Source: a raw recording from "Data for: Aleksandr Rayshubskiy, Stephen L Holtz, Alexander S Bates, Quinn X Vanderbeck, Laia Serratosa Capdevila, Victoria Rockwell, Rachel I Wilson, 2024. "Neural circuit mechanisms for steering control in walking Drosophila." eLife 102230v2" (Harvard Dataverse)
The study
The paper concerns neural circuits for steering in walking Drosophila. This deposit holds 177 two-photon trials of the central complex from four experimental and four control flies. File labels suggest GCaMP6f in E-PG compass neurons and the ATP-gated channel P2X2 in P-EN1 neurons, with controls lacking the P-EN1 driver; this is inferred.

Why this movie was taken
It is one of many trials, apparently collected to record E-PG calcium while puffs (presumably ATP) were meant to activate P-EN1 neurons. It was not chosen for what it shows. The living fly was probably tethered on a ball; walking is not shown. Top: green is channel 1 (inferred GCaMP6f), magenta the red detector (source unknown). Bottom: green dF/F of the same field, black-red-yellow-white for 0 to 1.2, relative to each pixel's 20th percentile. 250 frames, 0.2421 s each, cover 0 to 60.5 s. Inferred puffs: 4.9, 39.2 and 56.8 s. Each frame averages 3 volumes of 16 planes (nominal 5 µm steps), so depths overlap. It is smoothed and not motion-corrected; movement or noise can alter dF/F. Neuropil, orientation and lateral scale are unknown; puff substance, dose and site are unrecorded.

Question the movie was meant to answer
Does the green calcium signal change over the trial, where, and with any relation to the puffs?

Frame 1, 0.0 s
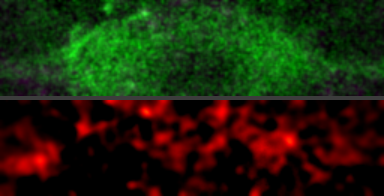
The arch of tissue is probably neuropil of the central complex, where the processes of E-PG compass neurons, inferred to carry GCaMP6f, overlap through the imaged depth. In other work, E-PG cells form a ring network: local excitation and broad inhibition let one group of neighbours stay active, and this calcium "bump" tracks the fly's heading. P-EN1 neurons receive heading input from E-PGs in the protocerebral bridge, combine it with turning signals, and project back to the ellipsoid body with an offset, pushing the bump around as the fly turns. Flies have no native P2X receptors, so an ATP puff should open P2X2 channels only in P-EN1 cells that express them, depolarise those cells and test whether their drive relocates E-PG activity.

Before the first inferred puff, at 4.9 s, the E-PG population looks close to rest. GCaMP6f is brightest along one flank of the arch, yet dF/F there is mostly near baseline, so that brightness probably reflects dense processes or more indicator rather than activity. The opposite flank shows a modest, patchy rise, perhaps a weak bump. Similar patches lie outside the arch, however, so noise or movement could explain it, and one frame cannot settle this.

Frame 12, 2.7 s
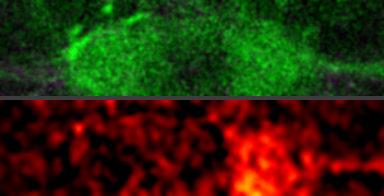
E-PG cells serving one flank of the arch have become active on their own, about 2 s before the first inferred puff, so P2X2 activation of P-EN1 cannot be the cause. Calcium there rises weakly from about 1.5 s and sinks again by 2.4 s, then jumps within a single frame at 2.7 s, from a mean dF/F of about 0.1 to 0.35, to fill a compact patch while the opposite flank stays low. That one-sided pattern fits a bump, in which neighbouring E-PGs excite each other and suppress the rest. One frame cannot show that this burst will last. The trigger is unknown; a turn or a change in the fly's behavioural state could have strengthened the bump or brought it here.

The process leaving this flank laterally brightens too, as expected if it carries neurites of the same active cells, possibly toward the gall, an E-PG target beside the central complex. The tissue barely shifts at this moment and the other flank is spared, so movement is a poor explanation. The patch noted here at 0.0 s was weak and gives little support for a stable bump.

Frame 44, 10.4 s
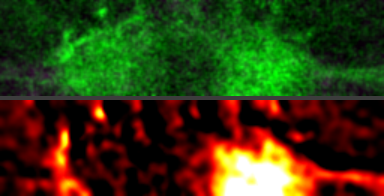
E-PG cells of the same flank now hold strong, sustained activity that began with the first inferred puff. The burst at 2.7 s lasted only one frame; from then until 4.8 s the flank was weakly active, mean dF/F about 0.1 to 0.25, brightest at the cut edge of the field. In the first frame after the 4.9 s puff activity doubles, and by 5.3 s the cells near the edge exceed the top of the dF/F scale. This step is far larger than the unprompted burst, and its timing suits P-EN1 cells, depolarised through P2X2, exciting E-PGs; in other work, activating P-EN neurons evokes calcium rises in E-PGs (PMC5440168). Startle, or a turn at that moment, could still contribute.

From 5.3 to 10.4 s the flank never returns to baseline. Its mean stays near 0.5 to 0.7, then climbs from 9.7 s to a second crest at 10.4 s, so the crest is a swell within one continuous bout rather than a new ignition. Five seconds far outlasts GCaMP6f decay, so the cells probably keep firing through recurrent excitation, unless ATP lingers.

The opposite flank's interior stays low, consistent with one inhibited side of the ring. The thin streaks on its outer border follow bright fibres displaced at 10.4 s and reflect movement rather than a second bump; correcting for that displacement leaves the crest in place.

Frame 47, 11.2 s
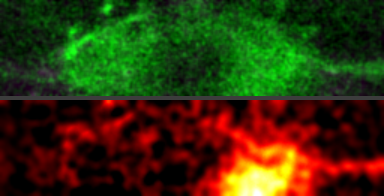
The E-PG cells of the active flank are easing off after their surge, but they are still active. Over about 0.8 s the saturated dF/F patch shrinks to a hot core at the cut edge, with weaker activity above it. GCaMP6f clears calcium signals over a few hundred milliseconds, so this pace suits reduced firing rather than complete silence; the lateral process also stays raised, as expected if its parent cells are still firing.

The opposite flank's interior does not rise as this one falls, so the bump has probably weakened in place rather than jumped across the ring, although activity could continue outside the field. No puff is listed here, so the decline may reflect ordinary changes in heading or state-dependent drive.

The tissue shifts slightly as the opposite flank's border streaks fade, supporting the earlier movement explanation. That shift carries tissue away from the cut edge, so lateral displacement alone would not hide the active patch; a depth shift could still contribute.

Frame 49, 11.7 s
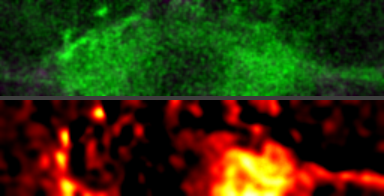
The E-PG cells of the active flank stay active rather than continuing to fall silent. After easing to a mean dF/F of about 0.5 at 11.4 s, their calcium holds at that level at 11.7 s, without the saturated core of the 10.4 s crest. Recurrent excitation could sustain such activity, with no puff listed here, so the earlier easing looks like the end of a crest on a continuing bout.

The flank looks brighter at the cut edge at 11.7 s, but this coincides with a tissue shift, and once the shift is allowed for the activity is level, so no rebound in firing is needed. The opposite flank's fibres and the lateral process move the same way, toward the cut edge and away from the active side, and the active patch's borders move with them, so its slight displacement is not evidence that the bump travelled around the ring. The lateral process looks sharp here because it has moved; its own signal is lower than at 11.2 s. The outer-border streaks reappear along the moved fibres while that flank's interior stays low, again favouring movement over a second bump.

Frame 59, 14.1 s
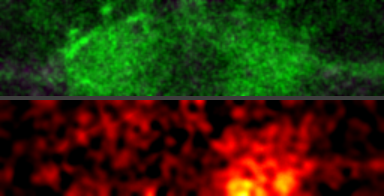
The E-PG cells of the active flank are settling to a lower level without falling silent. Their calcium drops by 12.1 s, recovers by 12.4 s, is still fairly high at 12.9 s, then falls by 13.4 s to about half its level at 11.7 s. At 14.1 s moderate activity persists, strongest at the cut edge. Recurrent excitation could hold this weaker bump while turning or state-dependent drive varies, but the bump may also be partly sliding into neuropil out of view. The opposite flank's interior gains no matching patch, so no jump across the ring is visible, and no puff is listed here.

The 12.4 s recovery occurs without the border streaks, so movement cannot easily explain all of the fluctuation. At 12.9 s the streaks return together with a bright lateral process, and that brightening is displacement, because it disappears when the shift is allowed for. Beneath it, the process has been raised throughout the bout, mostly in frames without displacement, and now fades along with its flank, so it probably does carry neurites of the same active cells.

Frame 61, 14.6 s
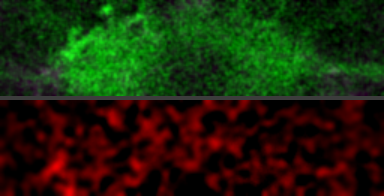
The E-PG cells of the active flank have abruptly stopped showing strong activity, ending a bout that had run without a break since the first puff about 9 s ago. Moderate activity holds through 14.3 s, still strongest at the cut edge, then falls close to baseline across the whole flank by 14.6 s, so the weaker bump I described as settling at 14.1 s did not last. No hot spot remains at the edge, unlike at 3.9 s. Firing has probably stopped sharply, perhaps as inhibition or reduced drive ended recurrent excitation, or as the bump moved into neuropil out of view. No puff is listed here.

The fall looks total because dF/F is measured against a level above this flank's quietest. In the raw GCaMP6f signal about two-fifths of the excess over the quietest level remains, a half-time near 0.17 s, which fits fast indicator decay after firing stops (decay rates of 1 to 5 per second in PMC5138832). The opposite flank keeps its brightness and its fibres are about as sharp as usual, and each frame averages many depths, so movement is not needed to explain the loss. The interior opposite shows no matching bump, so a jump across the ring is not supported.

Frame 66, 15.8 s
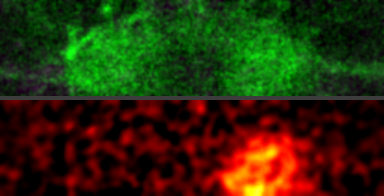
The E-PG cells of the previously active flank have switched back on after a brief quiet spell. Their calcium is still near baseline at 14.8 s, so the loss outlasts a single frame, as a real drop in firing should. At 15.1 s activity reappears, strongest at the cut edge, falters at 15.3 s, then strengthens and fills much of the flank by 15.8 s.

This edge-led return suits a bump sliding back from neuropil out of view, perhaps with a turn, but E-PGs at the edge could also have reignited first and recruited neighbours through recurrent excitation. No puff is listed, so this is an unprompted rise, and the first clear reignition since the long bout that followed the puff.

The opposite flank stays low, with little border streaking at 15.8 s, so lateral movement explains the rise poorly. The lateral process is still weak although its flank is active, so it is a poor reporter of a short, moderate bout, perhaps because only some of the active cells run in it.

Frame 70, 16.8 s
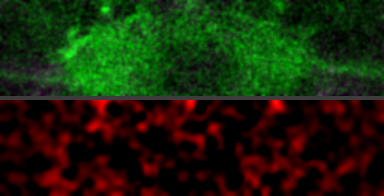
The E-PG cells of the active flank strengthen their firing, then lose almost all visible calcium signal at once. By 16.0 s the patch is brighter. By 16.3 to 16.5 s its hottest part lies at the cut edge, with weaker activity above, as if the bump were sliding toward neuropil out of view. By 16.8 s the whole flank is near baseline, with no puff listed.

The raw GCaMP6f signal keeps about a quarter of its excess over the flank's quietest level, a half-time near 0.13 s. That is at the fast limit of indicator decay, so these cells must have stopped firing almost immediately, through inhibition, lost drive or departure of the bump. The opposite flank's fibres soften slightly in this frame, but its brightness is almost unchanged and each frame averages many depths, so a depth shift could add only a little. The opposite flank gains no compact patch, so a visible jump across the ring remains unsupported.

The lateral process brightens modestly at 16.0 to 16.3 s while its flank is active, without strong border streaks, so some of its signal probably reflects firing.

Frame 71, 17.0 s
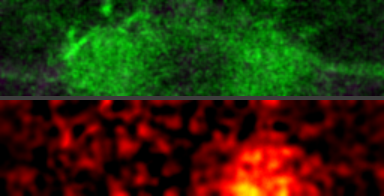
The E-PG cells of the active flank regain calcium within a single frame, to about two-thirds of the dF/F they had at 16.5 s and with the same layout: hottest at the cut edge and weaker above. GCaMP6f can rise this fast when firing resumes, so the simplest reading is that these cells paused for one frame and restarted in the same place. A ring that can reignite the same neighbours so quickly probably kept some of their excitation, or a heading input still favoured them; alternatively the bump swung briefly out of view and back.

The opposite flank's border fibres, slightly soft at 16.8 s, sharpen again as the signal returns, but that flank's interior stays similarly low in both frames and the tissue hardly shifts, so movement explains little of the change. The 14.6 s loss lasted a frame longer and recovered more slowly, so pauses of different length occur in the same sector. No puff is listed here, so P2X2 activation of P-EN1 cells is an unlikely trigger.

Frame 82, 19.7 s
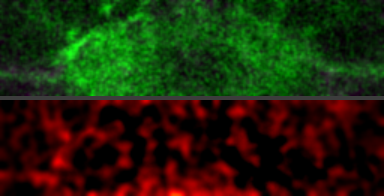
The E-PG bump leaves the active flank twice, and the second loss may show where it goes. At 17.5 s only a weak patch remains at the cut edge, and by 18.0 s the flank is near baseline. The opposite flank's border fibres stay sharp, so a depth shift explains this loss less well than at 16.8 s. Reduced firing or bump movement is more likely. Activity returns strongly by 18.5 s, again hottest at the edge, and weakens through 19.2 s.

By 19.7 s the flank is quiet, but a new low band of calcium lies along the cut edge between the flanks, with its peak near the midline. If the arch is part of the ellipsoid body ring, E-PGs in the hidden arc may now hold the bump, their signal just reaching the field. This modestly favours sliding out of view over silence, though tissue movement could also bring that arc closer. The opposite flank's interior stays low, and no puff is listed.

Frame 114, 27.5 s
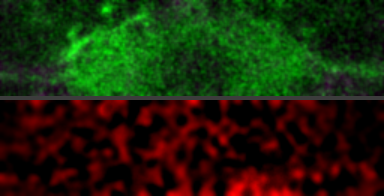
E-PG activity stays at the cut edge over this interval and drifts from the midline back toward the previously active flank. The midline band persists for about a second, to 20.7 s, then fades by 20.9 s, leaving that flank among its quietest states. Weak midline signal is back from 21.9 s. By 22.8 to 23.6 s a stronger band spans the midline and the edge of the active flank, and from about 24 s it lies mainly below that flank, where it stays and strengthens, reaching a short way in at 27.2 s. At 27.5 s a weaker patch remains there.

This gradual change of position over a few seconds supports a bump moving through partly hidden neuropil, probably as E-PGs hand activity to their neighbours while the fly's heading estimate changes. The path flickers, because the band vanishes for single frames at 23.8 and 24.8 s and returns in the next, so separate bursts in neighbouring sectors remain possible. Such short gaps look like brief pauses in firing rather than departures.

The opposite flank's border fibres show no matching sideways shift, so lateral movement explains the new position poorly. No puff is listed, so P-EN1 activation through P2X2 is not needed to explain it.

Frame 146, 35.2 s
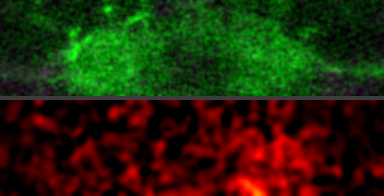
The E-PG bump stays on the previously active flank and gradually extends up from the cut edge, continuing the drift suggested at 27.5 s. Calcium forms a hot core at the edge by 28.7 s, broadens along it by 30.1 s and weakens by 31.3 s. At 32.6 s a faint patch lies higher in the flank, with little edge signal. By 34.0 s activity spans the edge and lower flank, and by 35.2 s it reaches much of the flank, still hottest at the edge. Probably E-PGs farther along the arch are being recruited by active neighbours while the heading estimate shifts slowly, though the same cells could simply be firing more strongly.

The advance is uneven, so this is not a smooth slide. The opposite flank's border fibres change shape at 35.2 s, so movement may add to that frame, but the flank was already filling at 34.0 s. The opposite flank gains no comparable patch, consistent with inhibition there. No puff is listed, so any response at 39.2 s must be judged against this already rising activity.

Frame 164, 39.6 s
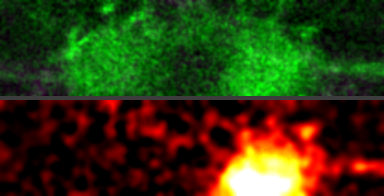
E-PG cells of the active flank now fire strongly around the second inferred puff at 39.2 s. The moderate activity reached at 35.2 s lasted to about 37.7 s, broken only by single-frame dips at 36.7 and 37.2 s, then eased to a low level by 38.4 to 38.6 s while faint signal at the cut edge reached the midline. The flank brightens in the two frames before the puff, to a level it had already reached unprompted at 37.4 s, then jumps to about twice that by 39.4 s. By 39.6 s the lower flank is beyond the top of the dF/F scale, brighter than at any time since the crest at 10.4 s.

The size and timing resemble the step at 5.1 to 5.3 s, which strengthens the case for P-EN1 cells, depolarised through P2X2, exciting E-PGs. The start before the puff means that an unprompted rise, perhaps with a turn, may have been under way and been amplified, and startle is not excluded.

The raw GCaMP6f signal brightens across this flank while the opposite flank does not rise and the tissue does not shift, so movement is unlikely. The lateral process rises too, probably with its active cells. The faint midline signal drops as the flank ignites, which could be a bump drawn into this sector, but it is too weak and too close to the cut edge to be sure.

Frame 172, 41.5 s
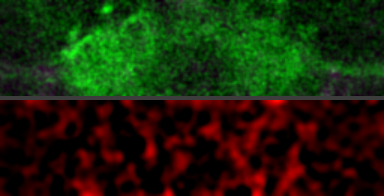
The E-PG cells of the active flank hold their post-puff activity for about 2 s, then lose it. Calcium stays beyond the top of the dF/F scale at 39.8 s, contracts toward the cut edge by 40.3 s and refills much of the flank by 40.6 s. It is weaker by 41.3 s and near baseline at 41.5 s. This outlasts GCaMP6f decay from one brief burst, so lingering P-EN1 drive or recurrent excitation among E-PGs probably sustained firing; the frames cannot separate them. It is much shorter than the roughly 9 s bout after the first puff, so the puff does not set a fixed duration. The fall could follow ATP clearance, P2X2 desensitisation, or the bump sliding out of view, though similar losses occurred without puffs.

The lateral process stays raised to 40.8 s, weakens at 41.3 s and is quiet at 41.5 s. It follows its flank without strong border streaks opposite, so firing probably contributes to its signal here. The raw signal keeps about two-fifths of its excess over the last 0.24 s, a half-time near 0.2 s, which fits GCaMP6f decay after firing stops without invoking movement. The opposite flank gains no compact patch, so no visible jump across the ring accompanies the loss.

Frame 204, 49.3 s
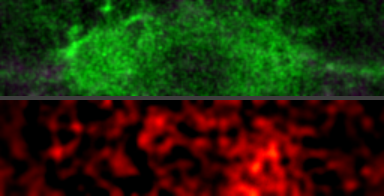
E-PG cells of the active flank have returned to intermittent firing without a puff. From 41.9 s their calcium flickers frame by frame between low and moderate, then forms a firmer bout from 43.3 to 43.7 s, the strongest of this interval, with a hot core at the cut edge. It is lost by 43.9 s and very low at 44.2 s. A second bout runs from about 44.9 to 46.2 s, followed by nearly 2 s of quiet to 48.1 s, and a weaker one reaches the lower flank by 49.3 s. The quick return shows that the loss at 41.5 s was brief, so it does not mark a lasting end to activity in this sector.

The bouts occupy roughly the same sector, which argues against the puff having left the bump durably displaced. E-PGs there may reignite repeatedly as drive varies, or the bump may swing in and out of the hidden arc. The bouts grow weaker and the quiet gaps longer, as if the drive that sustains the bump here is declining, or as if the bump spends more time elsewhere. At 44.2 s and through the later quiet spell the flank is darker than its surroundings, as expected if inhibition silences its cells. The opposite flank gains no compact bump, and all these bouts stay well below the post-puff surge.

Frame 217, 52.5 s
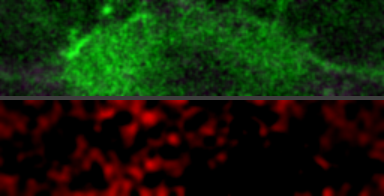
E-PG cells of the active flank fire in one more brief, unprompted bout and then fall quiet. Their moderate calcium at 49.3 s is gone by 49.8 s and stays low at 50.3 s. It returns by 51.0 s across the lower flank, strongest toward the cut edge, and is lost again by 51.5 s. By 52.5 s nearly the whole flank is dark, meaning at or below each pixel's 20th percentile, among the quietest states of the trial. Each switch takes about half a second, which GCaMP6f can follow, so firing probably starts and stops rather than simply fading.

No hot spot or midline band remains at the edge, so these frames do not show a bump sliding out of view. Inhibition or weak drive may have silenced these cells, or the bump may sit deeper in the hidden arc. Faint patches in the opposite flank's lower interior at 52.5 s could be a weak bump there, but similar flicker occurs elsewhere. The fibres shift little through the 51.0 s bout, so movement explains it poorly. No puff is listed.

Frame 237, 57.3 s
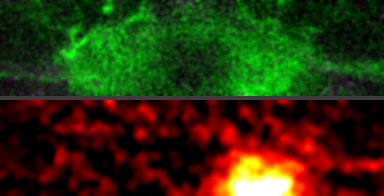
E-PG cells of the active flank switch from prolonged quiet to intense firing just after the third inferred puff at 56.8 s. From 52.5 s their calcium sits at or near the lowest level of the trial, with only a slight creep upward in the raw signal to 56.6 s and no bout. In the first frame after the puff, at 57.1 s, a patch appears at the cut edge, and by 57.3 s the lower flank there exceeds the top of the dF/F scale, with weaker activity above.

This is the clearest support yet for P-EN1 cells, depolarised through P2X2, driving E-PGs: each of the three puffs is followed by a surge in this sector, and here there was almost nothing beforehand to amplify. Startle or chance reignition remains possible within this trial. If a hidden bump existed, P-EN1 input may have moved it here; otherwise it may have ignited a silent sector.

Raw GCaMP6f brightens strongly and locally while the opposite fibres stay in place, so movement cannot explain the surge. The lateral process rises too, probably from firing. The opposite flank gains only scattered flicker, so the faint patches there at 52.5 s were probably noise.

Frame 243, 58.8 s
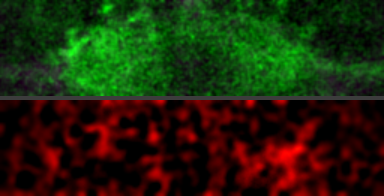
The E-PG cells of the active flank peak and then wind down, so the third post-puff surge lasts about 2 s. Their calcium is strongest at 57.6 s, about 0.8 s after the inferred puff, shrinks in steps to a weaker edge patch by 58.6 s, and is only faintly raised at 58.8 s. This resembles the second response, as expected if P-EN1 drive through P2X2 wanes while recurrent E-PG excitation fails to hold the bump; after the first puff, by contrast, activity held for about 9 s. The early steps are slower than GCaMP6f decay, so firing is declining gradually rather than stopping at once, and the last drop is within reach of indicator decay without invoking movement.

The last signal lies in the outer flank rather than at the cut edge, favouring fading in place over sliding out of view, although a small outward bump shift is possible. The outer-margin spot, brightest at 57.8 s, may be a moved fibre. The lateral process fades with its flank, again suggesting firing there. The opposite flank gains no compact bump.

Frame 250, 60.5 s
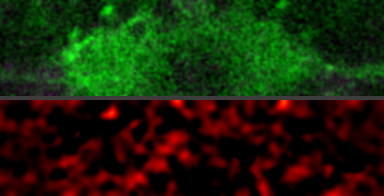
The E-PG cells of the active flank have fallen quiet, ending the third post-puff surge. Their faint calcium at 58.8 s fades to near baseline by 59.3 s, and only scattered flicker follows, without the hot core at the cut edge that marked earlier reignitions. Recurrent excitation therefore did not keep this sector firing once P-EN1 drive, if that caused the surge, had waned.

From 59.8 s, weak calcium patches appear across the inner, lower part of the opposite flank. They arrive together with streaks along its border fibres, so movement probably contributes. The streaks have faded by 60.5 s while some patches persist, so a faint bump there is possible, but the signal is too weak and diffuse to show a jump across the ring.

Over the trial, E-PG activity rises repeatedly in one flank, both spontaneously and after each puff. That fits P-EN1 excitation through P2X2, but controls are needed to exclude startle or chance.

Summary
E-PG compass neurons probably form a ring in which local excitation and broad inhibition keep one group of neighbours active. P-EN1 cells feed offset excitation back to them, moving this calcium bump as the fly turns. Here, one flank of the arch switched repeatedly between quiet and active, while the opposite flank never gained a compact bump. A one-frame burst at 2.7 s preceded any inferred puff. The 4.9 s puff was followed by one continuous bout, crested at 10.4 s and ended at 14.6 s. Surges around the second puff (39.6 s) and after the third (57.3 s) lasted about 2 s. Between puffs the flank reignited unprompted, as at 15.8, 18.5 and 43.7 s, but never as strongly as after a puff. Activity at the cut edge sat at the midline from 19.7 to 20.7 s and drifted back below the active flank by about 24 s, suggesting a bump partly hidden outside the field. By 60.5 s the flank was quiet.

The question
Yes, calcium changes, mainly in one flank and most strongly toward the cut edge. All three inferred puffs are followed by a step of about 0.5 in that flank's mean dF/F, larger than at random times in the trial. The third is clearest, because the flank had been quiet since 52.5 s; at the second, the rise began a frame or two before the puff, within the range of unprompted activity. In three other trials from two other experimental flies, all ten puffs were likewise followed by a surge low in the same side of the arch, and in some the bump left the opposite flank as it appeared. In one control trial without the P-EN1 driver, seven puffs gave no consistent step, although strong bouts occurred at other times. This fits P2X2-driven P-EN1 excitation of E-PGs, since P-EN activation excites E-PGs in other work (PMC5440168), and argues against startle alone. One control trial, inferred labels and a truncated field still limit the conclusion, and this movie itself shows no clear bump displacement.

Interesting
First, the flank switches on and off within one or two frames (14.6, 16.8, 51.5 s). The fastest losses leave a raw tail close to rapid GCaMP6f decay, and fibre blur does not generally accompany them, so firing probably stops abruptly. The network may be near an ignition threshold, or the bump may leave view. I am fairly confident of real changes at these cells. Imaging the whole ring with ball tracking would separate the two.

Second, the response to the first puff lasted about 9 s and those to the others about 2 s; in the other experimental trials they lasted about 2 to 4 s. P-EN1 drive may start the bump here while recurrent excitation, heading or behavioural state decides how long it stays. With one long example, confidence is low. Graded puffs, P-EN1 calcium imaging and ball tracking would test it.

Third, the opposite flank has bright raw GCaMP6f that varies by only about 2 percent after the first second. It may hold more indicator or denser processes, but steady firing would be absorbed into the 20th-percentile baseline. The asymmetry is clear; its cause is uncertain. A calcium-insensitive reference fluorophore, or silencing E-PGs to measure true baseline, could distinguish these.

